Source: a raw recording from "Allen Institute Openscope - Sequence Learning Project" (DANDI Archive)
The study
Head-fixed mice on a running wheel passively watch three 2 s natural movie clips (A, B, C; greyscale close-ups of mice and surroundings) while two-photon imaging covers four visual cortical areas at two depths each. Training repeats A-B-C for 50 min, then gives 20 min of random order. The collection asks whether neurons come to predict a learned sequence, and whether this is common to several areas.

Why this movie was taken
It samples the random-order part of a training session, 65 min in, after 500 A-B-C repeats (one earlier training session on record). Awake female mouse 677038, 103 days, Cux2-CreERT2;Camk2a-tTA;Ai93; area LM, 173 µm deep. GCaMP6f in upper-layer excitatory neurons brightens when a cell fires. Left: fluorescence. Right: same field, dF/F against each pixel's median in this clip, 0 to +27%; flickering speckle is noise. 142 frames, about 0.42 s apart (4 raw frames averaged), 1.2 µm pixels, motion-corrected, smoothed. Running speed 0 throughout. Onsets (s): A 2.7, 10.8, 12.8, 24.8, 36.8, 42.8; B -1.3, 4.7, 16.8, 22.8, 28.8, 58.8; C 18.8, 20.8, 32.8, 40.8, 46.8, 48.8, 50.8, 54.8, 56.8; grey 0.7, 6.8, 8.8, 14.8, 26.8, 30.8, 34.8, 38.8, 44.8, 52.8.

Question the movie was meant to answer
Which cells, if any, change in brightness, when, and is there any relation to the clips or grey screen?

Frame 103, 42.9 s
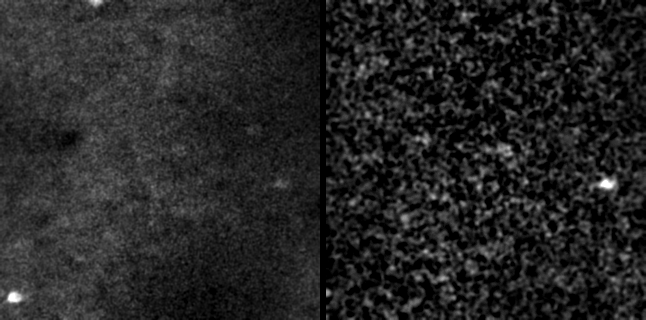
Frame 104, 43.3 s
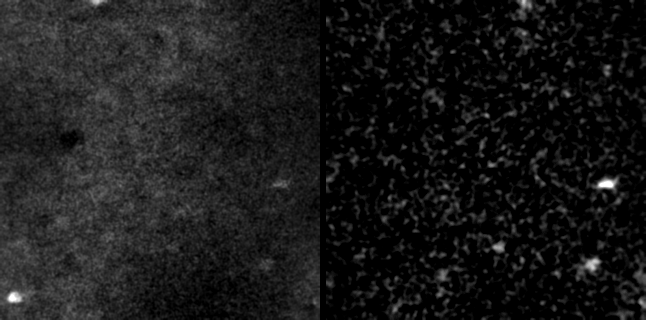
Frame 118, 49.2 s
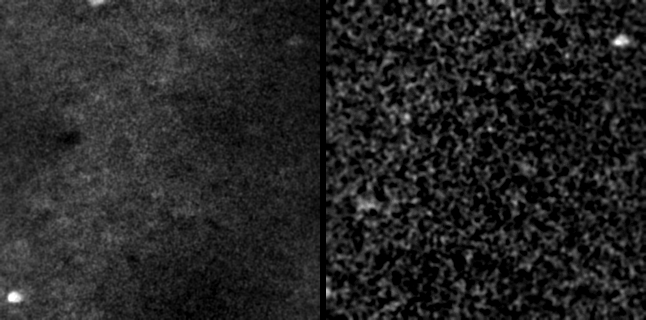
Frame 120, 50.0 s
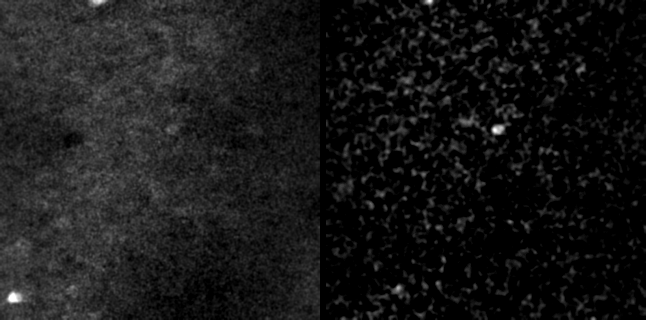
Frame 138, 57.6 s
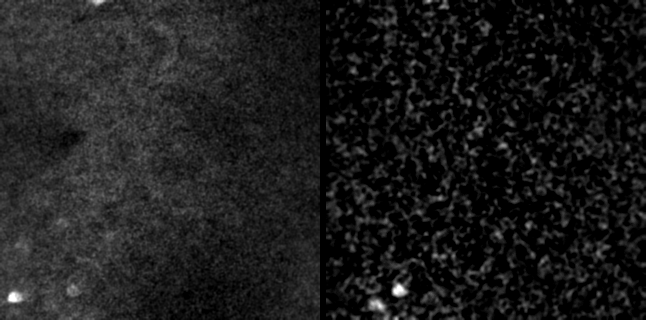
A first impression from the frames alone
The early-C cell fires strongly almost only when C follows C, an order never shown in training. The notes treat this cell as skipping trials, but its skips line up with the preceding stimulus. By the noted times it is strong in the C clips at 48.8, 50.8 and 56.8 s, all preceded by C. It is absent or weak in the five C clips preceded by B or grey (18.8, 32.8, 40.8 weak, 46.8, 54.8 s). One C-after-C (20.8 s) gave no response, so the split is 3 of 4 against 0 of 5 strong responses. A second early-C cell near the far upper side was faint in the C at 46.8 s and strong 0.4 s into the repeat (49.2 s), but is not visible at that phase of the repeat at 56.8 s. After A-B-C training, C after C is both a violated order and an immediate repeat. Possible causes are mismatch gain, short-term facilitation, sensory history, or slow drift, since all strong trials fall in the last 11 s. The split was found after looking and the trials are few.

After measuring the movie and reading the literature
A clip-C neuron varies; order-violation signal unproven
One mouse visual neuron responds to film clip C on all three recorded days, and in this minute 3 of its 4 responses to a repeated C were strong against 0 of 5 otherwise; on the other two days it also fired strongly after other clips or grey, so ordinary variability, perhaps with a modest boost for an immediate repeat, explains it better than a learned "wrong order" signal, which could not be tested directly.

The test that would decide this, the same cell before training and over the whole random block, cannot be run here; nor can eye position or pupil be seen. What follows rests on one cell in three one-minute clips.

The neuron is real and well tuned. A ring-shaped soma in upper-layer LM brightens within a second of the onset of clip C and at no A, B or grey onset in this minute. Three of four C-after-C trials are strong against none of five others, as the reader said, but 'almost only' is too strong: C after grey at 40.8 s is a clear response (14%, z 5.4), just under the half-maximum cut, and two more are weak ones.

The same soma was re-found one day earlier and six days later, C-selective both times. Six days later all eight C trials were strong, whatever came before. One day earlier, with no C-C pair, five of six were strong. The strong firing is therefore not reserved for C after C.

Is it a violation signal? Grey-C and A-C are also untrained, and neither is enhanced. Against my reading, the trained B-C tends to be weak when the mouse is at rest, over three trials (p 0.08 to 0.17). The one huge B-C response, 134%, came while the mouse ran at about 50 cm/s and touched display saturation, so it cannot be used against the idea. A learned order effect is unsupported, not excluded.

How surprising is the split? Shuffling trial labels gives at least one equally neat split in this movie 59% of the time. Late trials alternate high and low, so steady drift alone is not the cause. Motion and neuropil are small and no pixel of this soma is saturated here. Averaging to 0.42 s blurs peaks, but the area measure keeps the order.

Something modest may remain. By area, the two C-C trials six days later are the largest of eight, and ranks over both sessions give p=0.005 at three ROI sizes. Subtracting the pre-onset level, which leftover calcium raises, weakens this to 0.03-0.07. It rests on six trials, one a failure, and on a hypothesis chosen from this movie. Other C cells, and cells in two other mice, disagree in sign, and the reader's second cell shows no consistent preference.

My verdict, an inference: stable tuning with the variable gain known for natural movies, with about one chance in four of a small repeat boost like the sensitising cells of V1. Published V1 sequence work finds little order-error signal and suppression for a deviant repeat.

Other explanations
1. Immediate-repeat enhancement (sensitisation, or the particular cut from the end of C to its start), about 0.28. For: in the five non-repeat C trials directly followed by C, area rose in 4 of 5. Against: after pre-onset subtraction it rose in 3 of 5 at the standard ROI (20.8 s and one pair in 685 fell); 20.8 s is a plain failure; other C cells disagree in sign (up in 3 of 3 in this movie, 1 of 2 in 685, 0 of 2 in mouse 686385, 2 of 3 in mouse 688425). 
2. Learned order effect (violation boost or suppression of the trained order), about 0.05. For: at rest, trained B->C is lowest of 4 in 637, lowest of 6 in 685 and third of 5 here among non-repeat trials; combined p 0.08 to 0.17 by ROI size, 3 B->C trials, not significant. Against: grey->C and A->C are also untrained and are not enhanced (A->C 0.88, 0.90 of session mean); B->C gave 36.8% in 685. Untested: before against after training. 
3. Slow drift or arousal as the main cause, about 0.05. For: all strong trials come after 40 s; population mean z in C trials goes from 1.2-1.4 before 35 s to 1.6-2.3 after 40 s (includes this cell as 1 of 38). Against: alternation 48.8, 50.8 high, 54.8 low, 56.8 high; rho with time 0.45, p 0.22; running was 0 in this clip. 
4. Artefact as the main cause, about 0.02. Residual calcium: pre-onset levels in C->C trials are -0.3 to 4.6% here and 3.0 to 3.9% in 685; too small for peaks of 22-28%, but enough to weaken the area statistic about tenfold. Averaging 4 frames to 0.42 s can misstate peaks, but area keeps the order. Motion and neuropil are small. A slow focus change at this soma is not fully excluded.

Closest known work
Nearest: PMC8397750 (opened as passages): mouse V1 cells respond to repeated natural movies in temporally precise, stochastic episodes that vary in gain; same: a stable C episode with variable gain; differs: V1, GCaMP6s, weeks; the passages read show no clip-order analysis. 
PMC8873261 (opened as passages): some V1 layer 2/3 pyramidal cells sensitise over a 10 s high-contrast stimulus while others depress; same: cell-specific increase with ongoing stimulation; differs: contrast stimulus, V1. 
PMC10849505 (opened as passages): V1 layer 2/3 sequence learning; little evidence of prediction errors for wrong order, elevated activity at omissions; differs: gratings, 250 ms items. 
PMC12803279 (opened as passages): in V1 a repeat replacing the expected item was strongly suppressed despite global deviance; opposite sign to the C->C increase. 
PMC9981605 (abstract only): expectation violations raise gain of orientation tuning in V1. PMC8397766 (abstract only): natural-movie responses drift across sessions. 
Left as new, if real: a modest same-clip repeat increase in one LM cell over two days, six C->C trials.

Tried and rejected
Registration in a check failed on a function argument; redone by template matching. Neighbouring somata (55,262) and, in the trials printed, (98,270) had no C response (output truncated). An automatic repeat search over all detected cells gave mixed signs; few trials, cells not matched between mice. My first draft used the 134% B->C response as evidence against the violation reading without noting that the mouse was running and that the ROI touched saturation; withdrawn. I then tested whether trained B->C is weak at rest: same direction, not significant. The fixed-order V1 movie (15732) was not opened: other mouse and area, no C->C. Pre-training recording and full random block: not available here.

